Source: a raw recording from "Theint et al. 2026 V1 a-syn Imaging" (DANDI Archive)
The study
Lewy body dementias involve alpha-synuclein aggregates in cortical neurons and impaired visual perception. The authors inject primary visual cortex (V1) of Thy1-jRGECO1a mice with alpha-synuclein pre-formed fibrils, which seed aggregates, or a control solution, and image the awake mice through a cranial window over the following months.

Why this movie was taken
It is one of many recordings of spontaneous or visually evoked activity, not chosen for what it shows. Head-fixed mouse, upper layers of V1, 2 months after injection; fibrils or control is not stated. Two-photon imaging of jRGECO1a, a red calcium indicator that brightens when neurons and their processes fire; it does not report aggregates. Left: fluorescence, fixed contrast. Right: same field, dF/F above each pixel's 30th percentile in this clip, 0% black to +60% white, smoothed; faint flickering grain is photon noise. Gratings in one of 8 directions were shown to the opposite eye for 1 s, with 3 s gray between; onsets and directions are unknown. Excerpt of 0-59.6 s, 150 frames, each averaging 4 raw frames (10 Hz), so about 0.4 s apart. Pixels 1.1 µm. Rigidly aligned; motion in depth remains, bleaching uncorrected. Possibly rotated or mirrored.

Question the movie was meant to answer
What activity, if any, do V1 neurons show during drifting gratings, where and when?

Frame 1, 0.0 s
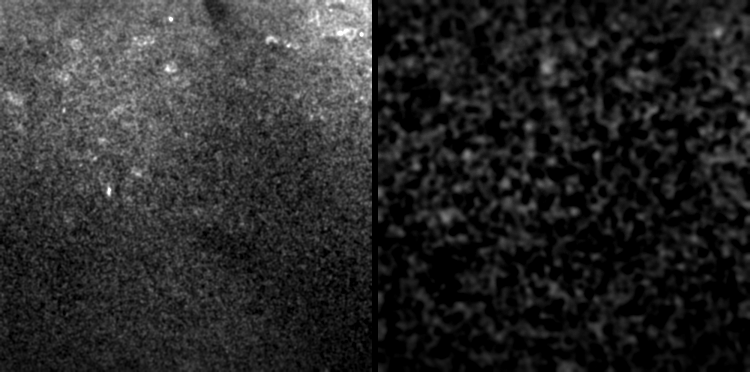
The tissue is the upper layers of mouse V1, where excitatory pyramidal neurons sit in a dense neuropil of dendrites and axons. Thy1-driven jRGECO1a labels mainly these pyramidal cells. When one spikes, calcium enters through voltage-gated channels and the indicator brightens. In Thy1-jRGECO1a mice the signal then halves in only about 0.11 to 0.18 s after the last response peak, measured under anesthesia [PMC6181368]. A brief burst can therefore come and go within one 0.4 s frame, and a signal lasting a second or more implies continued firing. In healthy mouse V1, a drifting grating typically recruits a sparse set of cells tuned to its direction, while locomotion and arousal raise activity more broadly. The experiment asks whether seeded alpha-synuclein aggregation alters such responses; this clip can show activity, but neither aggregates nor treatment.

At this moment the network looks mostly quiet. A few soma-sized patches stand out in the better-labelled neuropil, and the dark gap at one edge is probably a blood vessel, which holds no indicator and absorbs light. Much of the field is dim, so silence there is weak evidence. The compact, very bright spots are not bright in dF/F, so they reflect steady fluorescence, possibly indicator in lysosomes, where jRGECO1a is known to accumulate [PMC6181368]. One or two soma-sized spots are slightly above baseline, possibly weakly active cells, but barely separable from photon noise.

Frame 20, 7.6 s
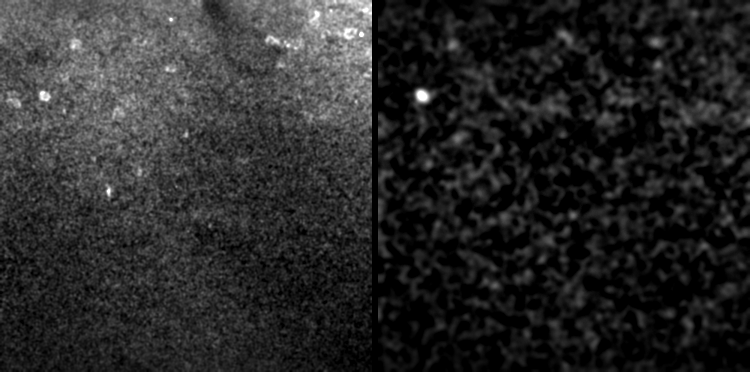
Firing in this patch of V1 is sparse, passing between small groups and single cells. At 0.8 s three somata, one beside the vessel, one upstream in the labelled tissue and one across the vessel's track, brighten together with a spot in dim tissue, and mostly fade by 1.2 s. A ring-shaped soma in the upper labelled tissue and another beyond the vessel then both saturate the dF/F scale at 2.0 s; the first stays bright at 2.4 s, and the second brightens again at 6.0 s. At 5.2 s the ring-shaped soma beside the steady bright spot saturates alone for a single frame. From 6.8 s to now a fourth cell, toward the field's edge, stays near or above the top of the scale, with a bright rim around a darker centre, as expected if the indicator is kept out of the nucleus.

Because this indicator decays quickly, the single-frame signals fit very brief bursts, while about a second of high signal in the edge cell implies sustained spiking.

The neuropil rises faintly with the 2.0 to 2.4 s event, perhaps from shared input, but it also rises at other times without it.

Sparse, separate groups would fit direction tuning. The onsets fall at different points of a 4 s cycle, so some may be spontaneous or offset responses.

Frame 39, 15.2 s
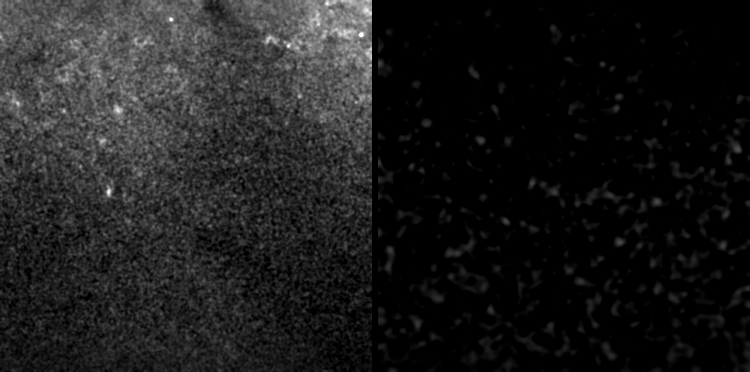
Firing shifts from single cells to a very brief shared event, then the patch falls quiet. The neuron active at 7.6 s declines over three frames and is near baseline by 8.8 s. At 8.0 s a small signal beside the steady bright spot saturates for one frame, probably another brief burst. At 10.0 s two other neurons in the labelled tissue brighten together, a third nearby rises more weakly, and the whole field lifts with them. All have gone by 10.4 s, which the fast decay of jRGECO1a allows after one short burst. Shared visual or arousal-related input could drive somata and neuropil together, although a signal confined to one frame cannot exclude a passing change in light collection or depth for the broad part of the rise.

No clear somatic event follows. Faint field-wide rises come at 11.6, 12.4 and 13.6 s, too weak and closely spaced to establish stimulus locking.

At 15.2 s signal falls by about a tenth across the field, in dim tissue too, while the fixed outlines of the labelled tissue keep their usual pattern. That argues against a large depth shift. A shared fall in neuropil activity or a change in light collection could cause it, and these cannot be separated here.

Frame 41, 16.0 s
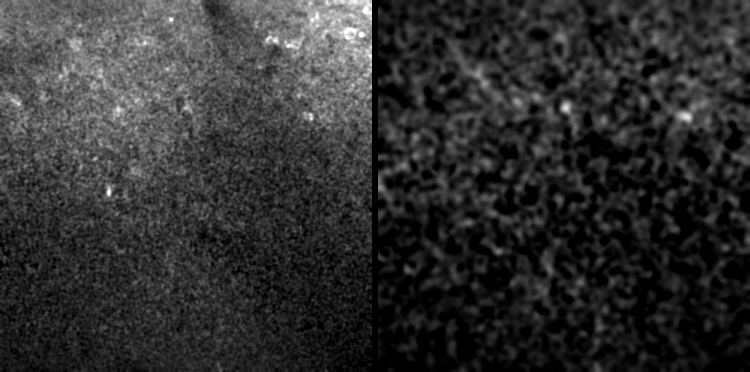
The field regains its brightness and two neurons probably fire together as it does. At 15.6 s the overall signal is back near its usual level, with the labelled outlines matching their usual pattern throughout, so the dip was not the tissue moving far out of the plane.

At 16.0 s two compact, roughly soma-sized spots, on either side of the vessel's dark track, rise clearly above the grain. A thin oblique process, probably a dendrite or axon, also brightens faintly along its length, with a lift across the upper neuropil. Calcium entry after a brief burst could do all of this within one frame, and shared input to the cells and their surroundings would explain the common timing. A small focus change remains possible for the faint process. Persistence of the somata into a further frame would favour firing.

Coming 2.4 s after the faint neuropil rise at 13.6 s, this event does not strengthen the case for a 4 s stimulus rhythm.

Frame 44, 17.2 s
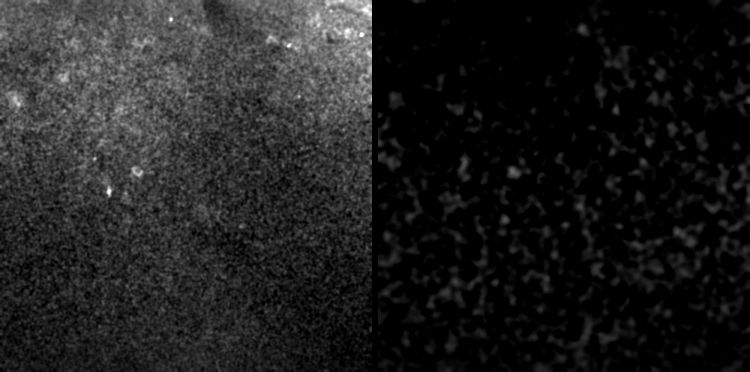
The pair of neurons winds down and the ring-shaped soma beside the steady bright spot takes over. Of the two spots that rose at 16.0 s, the one across the vessel's track holds its level at 16.4 s and is gone at 16.8 s, while the one beside the vessel has halved by 16.4 s and then fades. Such falls are no faster than jRGECO1a allows, so brief bursts in these two neurons remain the simpler reading.

At 16.8 s the ring-shaped soma rises to about 40% above baseline, with weaker spots toward the edge of the better-labelled tissue. This is the same neuron that fired at 5.2 s. By 17.2 s its signal has dropped by more than half while its rim is still in view, as expected when firing stops and calcium is cleared. That makes it a good firing candidate.

By 17.2 s the whole field has dimmed again, though the fixed outlines of the tissue keep their usual pattern. Less shared neuropil activity or poorer light collection would fit better than displacement. The neuron's two bursts lie 11.6 s apart, close to three grating cycles, but two events cannot show locking.

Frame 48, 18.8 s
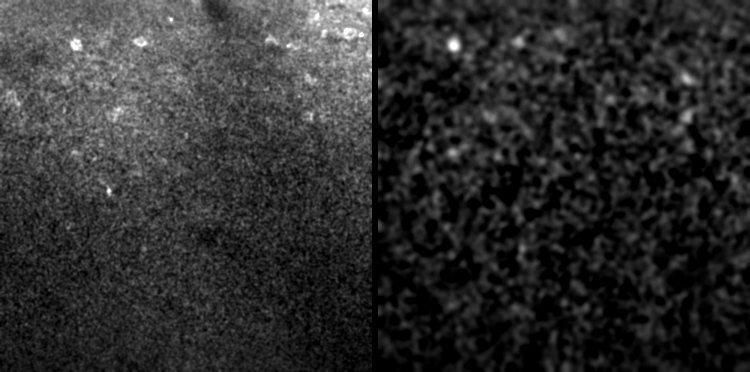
Firing resumes, with neurons brightening one after another. The neuron that fired at 16.8 s has cleared its calcium by 18.0 s, when it is back at baseline.

At 18.0 s another neuron in the labelled tissue rises to about 45% dF/F, then to less than half of that at 18.4 s. It is a cell whose outline is visible through most of the clip so far and which rose weakly in the 10.0 s event, so a short burst is more likely than a cell passing through the plane.

At 18.8 s a soma in the upper labelled tissue nearly saturates the scale around a dark nucleus, the strongest firing signal here. A neighbouring ring-shaped soma, the one that saturated at 2.0 to 2.4 s, rises with it to roughly a third above baseline, so it probably fires too, more weakly. Two cells below the bright corner also rise.

Shared input could recruit these cells together. With grating onsets unknown, stimulus locking remains unproven.

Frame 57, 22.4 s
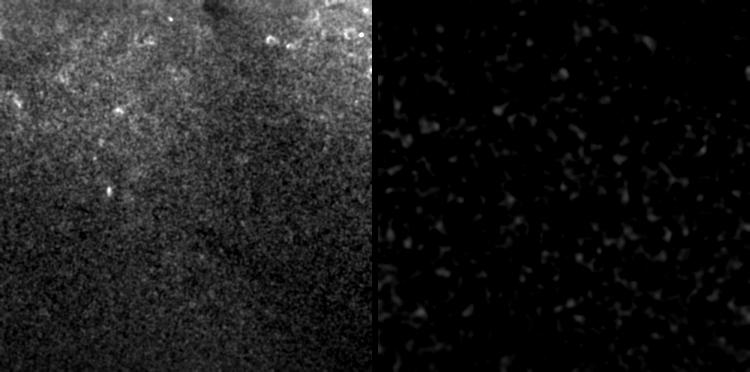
The neuron that began firing at 18.8 s peaks, winds down gradually, and is followed by a burst in another cell before the patch goes quiet. By 19.2 s its calcium signal is larger and fills the soma; it then falls step by step through 19.6, 20.0 and 20.8 s and reaches baseline at 21.2 s. Because this indicator decays quickly, a tail of more than a second suggests spiking that tapers rather than one short burst. The neighbouring ring-shaped soma peaks at 19.2 s as well and fades sooner, so the two probably share input.

At 20.4 s the ring-shaped soma beside the steady bright spot rises sharply again, to nearly 50% dF/F, with a broad lift of the field, and is down to about a quarter of that by 20.8 s. It is the neuron that fired at 5.2 and 16.8 s, and this burst comes 3.6 s after the last, close to one grating cycle.

From 21.2 to 22.4 s dF/F sinks across the field, even in dim tissue, while fixed outlines persist. Lower shared neuropil activity or reduced light collection explains this better than displacement. No clear somatic response appears in that stretch.

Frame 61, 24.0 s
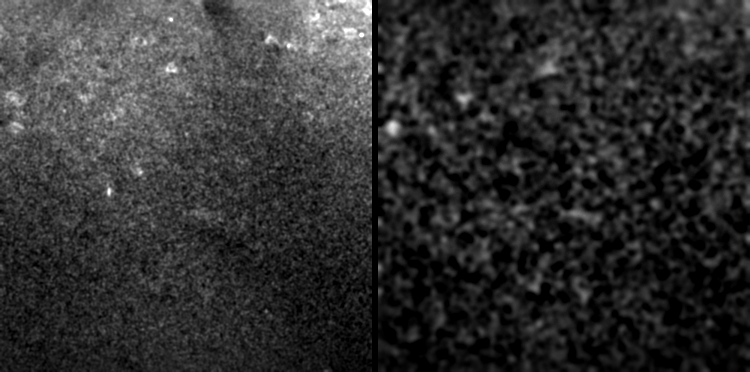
Activity stays low, then several neurons brighten together. At 22.8 s a soma beyond the vessel brightens, in raw fluorescence as well as dF/F, and is dim again by 23.2 s, as a brief burst read by a fast indicator would be. The field as a whole is near its dimmest at 23.2 s and still low at 23.6 s, yet the outlines of labelled cells keep their usual pattern, including a pair at the field's edge with little dF/F.

At 24.0 s dF/F lifts across the whole field, even in dim tissue. The lower cell of the edge pair rises well above this, to over 40%, and is the best firing candidate. A soma near the vessel, the one that brightened at 0.8 s, and another soma-sized patch rise less, and a short process, probably a dendrite or axon, brightens faintly in dim tissue. Cells and surrounding neuropil rising together suggests shared input, although a change in light collection could add to the diffuse part.

Persistence of the edge cell over the next frames would favour firing. Without grating times, stimulus locking remains untested.

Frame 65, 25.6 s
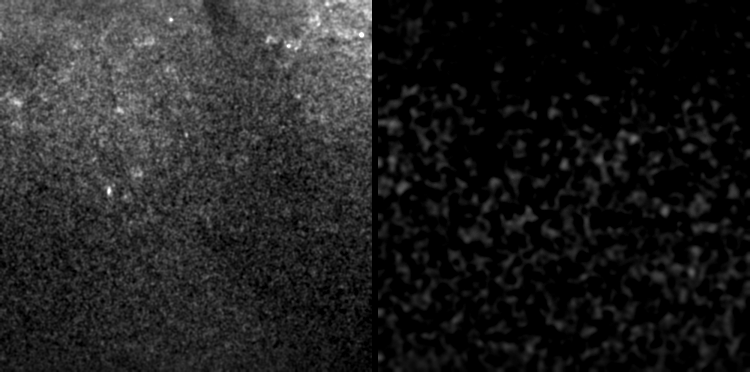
Several neurons fire in a loosely shared event that lasts more than a second, and the patch then quietens. The lower cell of the edge pair, which jumped at 24.0 s, stays clearly raised at 24.4, 24.8 and 25.2 s and fades at 25.6 s. With an indicator that halves in a fraction of a second, that plateau points to continued or repeated spiking rather than to one burst.

The soma near the vessel that rose at 24.0 s is still raised at 24.4 s. At 24.8 s the edge-side neuron that fired at 6.8 to 7.6 s, a soma beside the vessel and a third signal across the dim tissue brighten together, with a faint thin oblique process, probably a dendrite or axon. All three are weaker at 25.2 s and near baseline by 25.6 s. Shared input could recruit them in this order, some cells leading by almost a second.

At 25.6 s the upper neuropil falls below baseline while the dim tissue keeps its flicker and the fixed outlines persist, so shared activity has probably subsided rather than the tissue moved away.

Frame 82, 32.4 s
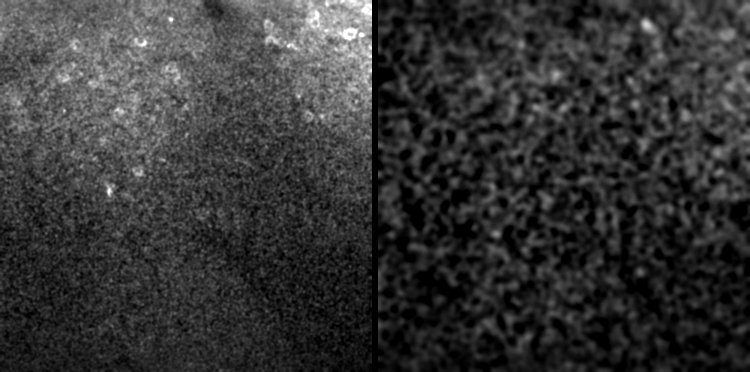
Individual neurons fire one after another, several of them cells seen before. At 26.8 s dF/F is low almost everywhere, though the outlines stay in place. A soma toward the field's edge saturates the scale for one frame at 28.0 s. It has no steady rim, so a very brief burst and a passing cell are both possible. At 28.8 s the ring-shaped soma beside the steady bright spot fires again, stays bright at 29.2 s and falls sharply by 29.6 s with its outline visible. Its bursts so far, at 5.2, 16.8, 20.4 and 28.8 s, are separated by about 11.6, 3.6 and 8.4 s, all near multiples of the 4 s grating cycle, which suits a visually driven cell.

At 30.0 s several somata rise with the whole field. The edge-side neuron that fired at 6.8 to 7.6 s and 24.8 s then builds from 30.4 s, saturates at 30.8 s and declines through 31.6 s, probably sustained spiking, while its surroundings stay low.

At 32.4 s dF/F lifts broadly, most in the labelled tissue around the bright corner, where a soma rises further. Shared neuropil input is likely to contribute, since the labelled outlines show no sign of displacement.

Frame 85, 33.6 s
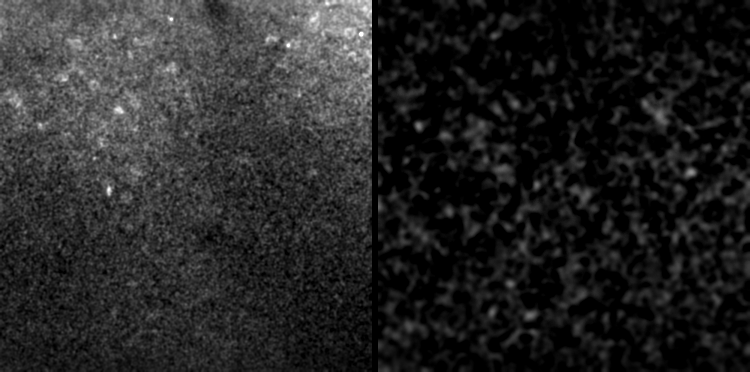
A small group of neurons fires together and then falls quiet. At 32.8 s a soma near the vessel brightens sharply together with one upstream in the labelled tissue and one across the vessel's track, and a spot in dim tissue rises with them. All four persist at 33.2 s, the first already weakening, and are near or back at baseline by 33.6 s. Two frames of signal fit a short volley of spikes and clearance at the speed of this indicator.

This is the same set that brightened together at 0.8 s, 32.0 s earlier. Eight grating directions at one per 4 s also take 32 s, so the group may be responding to the same direction on its next presentation, if the directions run in a fixed order, which is not known. A chance recurrence of four cells is less likely.

Several further spots appear at 33.2 s, two of them strong, with a weaker rise in the ring-shaped soma beside the steady bright spot and a lift across the field. Shared input could recruit them. By 33.6 s the field has returned close to its usual level.

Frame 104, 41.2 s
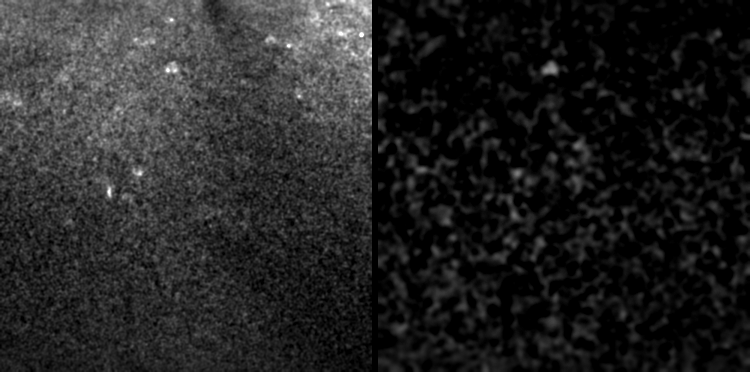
Single neurons fire in turn, and one fires twice. At 34.8 to 35.2 s dF/F is low almost everywhere, with outlines intact. As the field recovers, a ring-shaped soma left of the vessel rises modestly at 35.6 to 36.0 s. At 36.4 s the edge-side neuron that fired at 30.8 s brightens strongly and is at baseline by 36.8 s, and it does the same at 40.4 s, exactly 4.0 s later. Single-frame signals of this kind fit very brief bursts, and the spacing equals one grating cycle, although this neuron's earlier bursts were less regular.

The ring-shaped soma beside the steady bright spot is weakly raised at 36.8 to 37.6 s, 32 s after its burst at 5.2 s. At 37.6 s a compact soma about 12 µm from the ring that rose at 36.0 s fires while its surroundings stay low, and partly fades by 38.0 s. That distance makes it more probably an adjacent cell than another slice of the same one.

At 38.8 to 39.2 s the whole field lifts, with two cells below the bright corner rising at 39.2 s. At 40.0 s the lower cell of the edge pair rises, and at 41.2 s a soma near the vessel brightens modestly.

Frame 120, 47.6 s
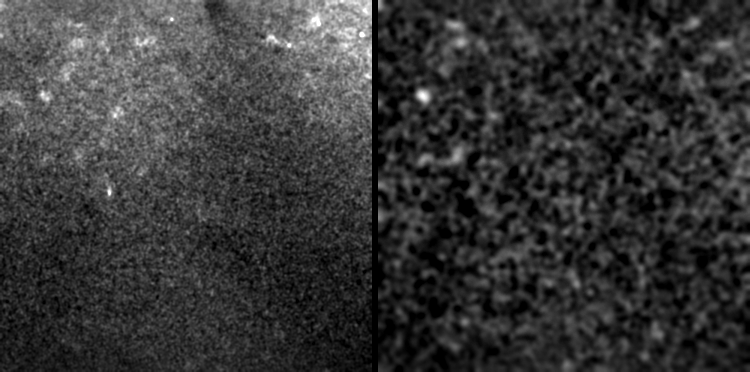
Individual neurons again brighten in turn, ending with a strong burst. At 42.0 s a soma in the better-labelled patch brightens for the first time, in a short burst that is much weaker by 42.4 s, when a neuron in the upper labelled tissue rises. This second neuron, which fired strongly at 18.8 to 19.2 s, is near baseline by 44.0 s and rises again at the same position at 45.2 to 45.6 s, with a clear rim. Two bursts of one cell are the simplest reading, since the fixed outlines of the tissue show no comparable change. The ring-shaped soma beside the steady bright spot also rises weakly at 45.2 to 45.6 s.

From 46.4 to 47.2 s the ring-shaped soma that fired at 2.0 s brightens progressively and has fallen by half at 47.6 s. A rise held over three frames argues for sustained firing rather than a better-focused rim.

At 47.6 s the edge-side neuron that fired at 36.4 and 40.4 s is again bright, with weaker patches nearby. The whole field lifts too, even in dim tissue, but far too little to explain this cell. Firing is irregular in this stretch, and grating locking is not evident in it.

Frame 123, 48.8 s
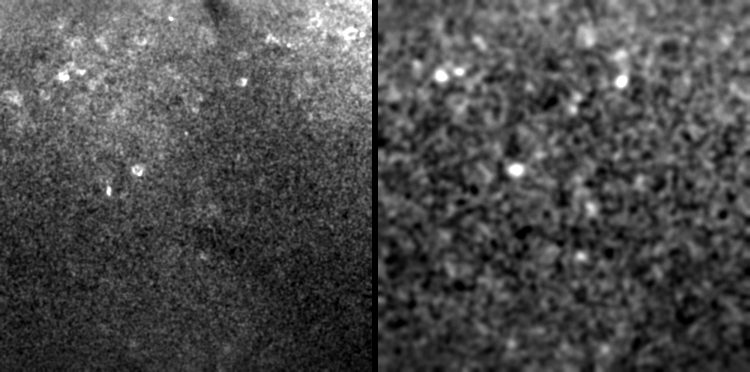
Several neurons fire together at 48.8 s, the clearest shared event so far. The ring-shaped soma beside the steady bright spot, quiet at 48.0 s, is already well raised at 48.4 s and nearly saturates the scale at 48.8 s. A soma in the better-labelled patch follows the same course, with a smaller neighbour rising beside it, and a compact signal near the vessel also climbs over these frames. Growth over two frames in cells that hold their position supports real recruitment.

Another cell, across the vessel's track, appears at 48.8 s with no outline beforehand, so a sudden burst and entry into the plane are both possible. The whole field lifts by nearly a fifth, even in dim tissue, which could be neuropil driven by the same input. The tissue's fixed outlines match slightly less well than usual at 48.0 s, so a little brain movement may accompany it.

The ring-shaped soma also fired at 16.8 s, 32.0 s earlier, which is the time eight grating directions take. Visual drive would fit, perhaps boosted by arousal. The edge-side cell that was bright at 47.6 s falls by about half and stays partly raised, so it probably keeps firing weakly.

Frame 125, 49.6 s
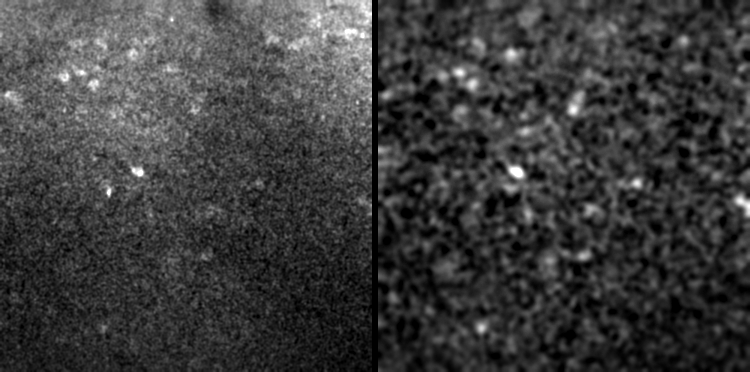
The shared event peaks at 49.2 s, with a local cluster of neurons firing together, then begins to fade. The ring-shaped soma beside the steady bright spot brightens further until signal fills it at 49.2 s, and it is still near the top of the scale, smaller and lopsided, at 49.6 s. For an indicator this fast, a high signal over three frames means continued spiking. In the better-labelled patch, the smaller neighbour of the saturated soma also becomes very bright at 49.2 s, and a third adjacent cell joins them. Shared local or visual input could recruit such neighbours.

By 49.6 s all three have dropped, the first most sharply, but they remain well above baseline, and the field-wide lift is declining rather than gone. Calcium clearance explains this course. The fixed outlines match least well of the whole clip at 49.6 s, so some movement of the brain also occurs here, as might accompany arousal or locomotion.

The cell across the vessel's track has lost most of its signal by 49.2 s, which fits either one brief burst or a passing cell. A soma-sized signal at the field's edge, bright at 49.2 s, strengthens slightly at 49.6 s, as a later-firing or newly entering cell.

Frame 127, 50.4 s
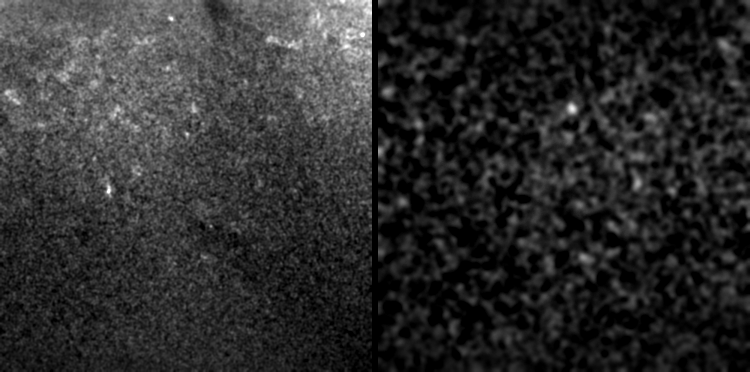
The shared event winds down, cell by cell. The ring-shaped soma beside the steady bright spot is at roughly half its earlier signal at 50.0 s and close to baseline at 50.4 s. In the better-labelled cluster the first soma is still bright at 50.0 s, the other two are weaker, and all have faded by 50.4 s, as the field-wide lift also subsides. This graded decline is what tapering firing and calcium clearance would produce. A little residual movement is possible, because fixed outlines still match slightly less well than usual, but it is not needed to end the event. The edge soma goes at 50.0 s, earlier than the others.

A compact signal near the vessel behaves differently. It holds its position across all three frames, weakening at 50.0 s and brightening at 50.4 s while dF/F falls almost everywhere. Renewed spiking in one neuron could do this, as could a steeply running dendrite drifting slightly through focus. A weaker spot farther across the dim tissue fades more gradually, as clearance would predict. Nothing in this decline can itself be tied to a grating.

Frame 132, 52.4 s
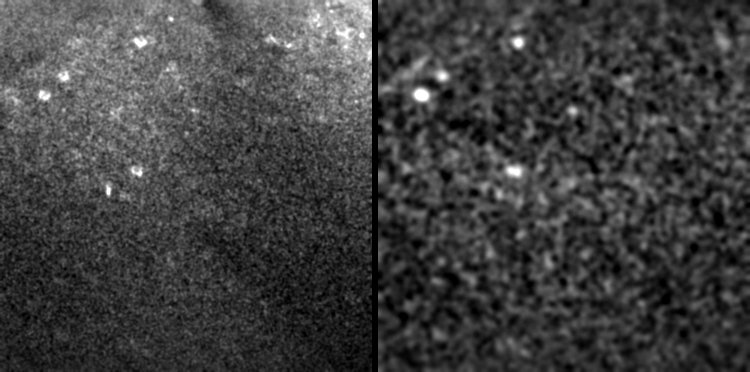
Several neurons fire together again by 52.4 s, in a shared event comparable to that at 48.8 s. The ring-shaped soma beside the steady bright spot is clearly active again at 52.0 s, then brighter still. The soma in the better-labelled patch that led the last cluster is also rising at 52.0 s. Nearer the edge, the repeatedly active neuron rises at 50.8 s, weakens by 51.6 s, then returns strongest of all at 52.4 s. A soma in the upper labelled tissue, dimly outlined at 51.2 s, joins at 52.4 s. The field lifts too, but far too little to explain these four cells, and the tissue's fixed outlines keep their usual pattern.

The compact signal beside the vessel stays raised in place throughout, which suits repeated spiking in one structure better than a single burst.

The ring-shaped soma's rises at 48.4 and 52.0 s are 3.6 s apart, one 4 s cycle within the sampling and response jitter. It fired in the same sequence at 16.8 and 20.4 s, 32 s before its bursts at 48.8 and 52.4 s. A cell responding to consecutive directions in a repeated order would do this, so visual drive is likely for this neuron, though onsets are not recorded.

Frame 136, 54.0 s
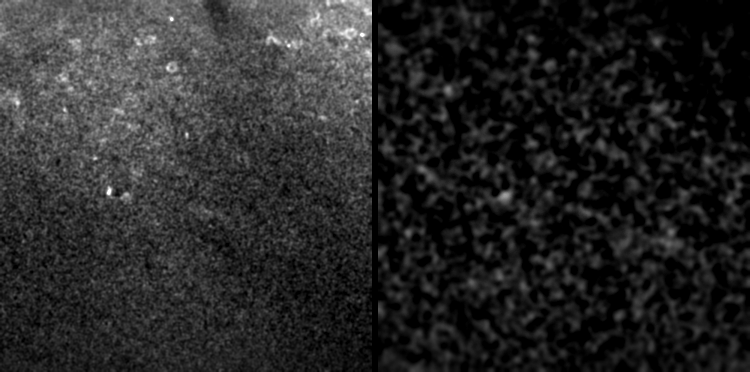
The shared event passes to a second group of neurons. A soma near the vessel saturates at 52.8 s and stays well raised at 53.2 and 53.6 s until mainly its rim remains at 54.0 s. An upstream soma in the labelled tissue and a spot in dim tissue rise in the same frame, follow nearly the same course and end at the same time. With a fast indicator, more than a second of signal implies continued firing, and the common start and end imply shared input. These are three of the four signals that brightened together at 0.8 s and at 32.8 to 33.2 s, so they behave as a co-active group.

The earlier cells taper more quickly, except the ring-shaped soma beside the steady bright spot, which stays moderately raised until 53.6 s. One new compact spot persists there, and a short oblique process, probably a dendrite or axon, brightens at 53.6 s.

At 54.0 s dF/F sinks across the field, even in dim tissue, as the group falls quiet. Fixed outlines keep their usual pattern, so the end of a shared response explains this better than displacement.

